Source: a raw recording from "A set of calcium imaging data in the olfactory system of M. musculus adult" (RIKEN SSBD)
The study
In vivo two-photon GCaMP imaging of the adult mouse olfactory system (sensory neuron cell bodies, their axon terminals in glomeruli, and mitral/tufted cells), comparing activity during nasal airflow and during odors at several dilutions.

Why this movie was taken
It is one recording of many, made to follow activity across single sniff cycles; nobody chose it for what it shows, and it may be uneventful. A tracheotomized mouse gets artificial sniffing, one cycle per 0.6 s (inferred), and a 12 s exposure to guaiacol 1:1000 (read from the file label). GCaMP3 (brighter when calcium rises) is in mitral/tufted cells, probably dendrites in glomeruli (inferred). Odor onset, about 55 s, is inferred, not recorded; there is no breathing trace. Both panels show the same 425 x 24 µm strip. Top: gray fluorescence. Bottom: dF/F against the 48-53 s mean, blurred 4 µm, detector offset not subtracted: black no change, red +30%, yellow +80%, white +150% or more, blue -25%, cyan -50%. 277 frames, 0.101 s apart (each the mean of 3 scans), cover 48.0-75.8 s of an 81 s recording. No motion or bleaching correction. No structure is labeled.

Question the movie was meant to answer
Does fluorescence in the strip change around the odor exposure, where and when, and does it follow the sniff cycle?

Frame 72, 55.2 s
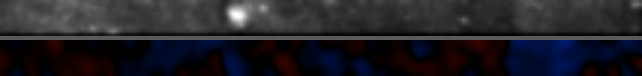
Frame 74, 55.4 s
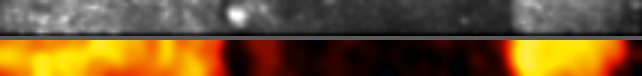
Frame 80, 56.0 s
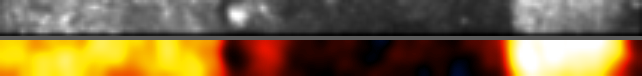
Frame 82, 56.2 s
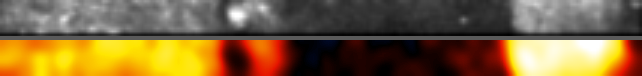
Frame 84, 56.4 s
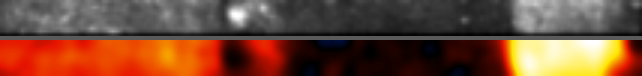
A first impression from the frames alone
The patch shuts down in sniff-timed steps, fastest while each new pulse excites its neighbor. From my earlier full-rate notes: the patch drops about 9 points per 0.1 s while the territory is rising and about 3 points per 0.1 s in between. The sparse sheets show only the overall fall. Passive calcium clearance should not speed up with each inhalation. Inference: each odor pulse actively deepens the shutdown, through further receptor neuron block, presynaptic GABA-B/dopamine inhibition, or feedforward inhibition driven by neighboring glomeruli. The phase of the fall relative to inhalation could separate these.

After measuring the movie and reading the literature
Fading odor response drops in sniff-timed steps
In repeat recordings from one spot in a mouse olfactory bulb, the response to guaiacol fades in steps timed to each artificial sniff, dropping fastest while a neighboring region lights up, but where speeds could be compared the drops were no faster than the spot's ordinary calcium decay, so they do not show that each sniff pushes it down.

The test that would decide cause was not available: no skipped sniffs, no input recording, no other dilution. What follows concerns one patch in one field, recorded four times.

Guaiacol drives a patch of mitral/tufted neuropil (probably one glomerulus, inferred) to over three times its resting brightness; over about three seconds it fades toward or below rest, while a larger territory keeps pulsing with each artificial sniff. The first reader saw that fade happen in steps, fastest as the territory rises. That holds in 18 of 21 sniff cycles across four movies; the three exceptions are all first cycles, and from the second cycle on it is 17 of 17. A smooth fall with measured noise cannot do it, every part of the patch shows it, the unresponsive strip between does not, and averaging three scans per frame does not create it in simulation.

The reader argued that passive clearance should not speed up, so each pulse must actively deepen the shutdown. That argument fails where it can be tested. After the odor the patch pulses again, and at the same brightness those pulses fall faster: the fade was steeper in 0 of 18 brightness bins. Above 140% brightness there was mostly nothing to compare, and in two of four movies the largest single drop of the fade, starting from a higher level, was slightly larger in points than any recovery drop. Recovery drops may also contain inhibition. So active deepening is unnecessary, not excluded.

What does need explaining is timing. In mid-fade the remaining modulation lags the territory by 0.45-0.51 cycle in four of four movies, with or without correcting for calcium decay. At onset the lag is 0.02-0.05 and in recovery the patch is slightly early. A small neighboring region that also declines keeps a short lag. Input therefore seems low around each pulse and higher 0.3 s later. Brightening between pulses, the most direct sign, occurs in only two of four movies.

Receptor neurons silenced at peak odor, presynaptic or feedforward inhibition, or a slow excitatory path could each do this. Inhibition from the visible territory alone is unlikely, since the patch recovers nearly in phase with it.

Nearest opened paper, PMC8059884, already shows adapting and excited-then-suppressed glomeruli over repeated inhalations; PMC6597857 shows inhalation-linked suppression. The half-cycle lag during collapse is what remains, not found in the passages read. The likely source paper and Lecoq 2009 could not be read, so its absence from print is not established.

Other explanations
1. Active inhibition at each pulse (GABA-B, dopamine, feedforward) contributing to the fall: about 30%. For: antiphase timing, 4 of 4. Against: 0 of 18 matched bins need extra speed; the territory still pulses while the patch recovers nearly in phase with it, so a fixed lateral inhibition from the visible territory is not enough. Not excluded above 140% brightness. An interruption of input by inhibition fits as well as receptor block.
2. Smooth passive decay with noise: under 1%.
3. Crosstalk, detector or motion: about 2%. Middle strip lacks the negative sign; in the silent period patch modulation is 0.8-1.4 points. No motion correction was applied and shift was not tracked; four parts of the patch agree.
4. Averaging of three scans: about 1%. In 200 simulations an in-phase shrinking input kept a lag of -0.02 to 0.01 cycle after the same averaging.
5. Indicator saturation: about 5%. Cannot be excluded at the first cycles; the lag persists to low signal levels.
6. A general property of declining regions: unlikely; the small region right of the bright cell also declines but lags 0.04-0.2 cycle through 60.4 s. One region only.

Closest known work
Nearest opened: PMC8059884 (passages), mouse mitral/tufted glutamate and calcium imaging. Same: repeated inhalations give adapting, suppressive or biphasic responses (3.5% of glomerulus-odor pairs biphasic), more adaptation at higher concentration, suppression already in the glutamate signal. Left as new: the half-cycle lag of the remaining modulation during the fall, not described in the passages read.
PMC6597857 (opened): inhalation-linked phasic suppression in mitral and tufted cells (9% and 2% of responses; also to clean air). Differs: inhalation-triggered averages, not a strong response collapsing over several sniffs.
PMC7378796 (opened): tufted cells hyperpolarize just after inhalation. Differs: electrophysiology, no collapse.
PMC11908152 (opened): glomerular output falling at high concentration, explained by inhibition; says its decrease is not rapid adaptation; no sniff timing in passages read.
PMC7335155 (opened): receptor-neuron antagonism; no sniff timing in passages read.
PMC6666444 (Lecoq 2009, peripheral adaptation at high concentration): could not be opened; title only, possibly closer.
PMC6367436 (abstract only): sparse lateral inhibition.

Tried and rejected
Smooth fall plus noise. Common brightness or negative crosstalk. Edge or one-sided region. Three-scan averaging making the lag. Dependence on assumed decay time: none seen. 'Steps are faster than clearance': 0 of 18 matched bins. My own first folded phase curves had a sign error and are withdrawn; corrected pooled fall drive is lowest in the first and last sixths of the cycle (-84, -62) and highest at 0.5-0.83 (+67, +53), while before the odor it is highest at 0-0.17 (+98). Six samples per cycle do not separate a brief pause from a late pulse. My earlier statements that no drop exceeded recovery in absolute points, and that movie 9 had a matched-level exception, were wrong and are replaced.

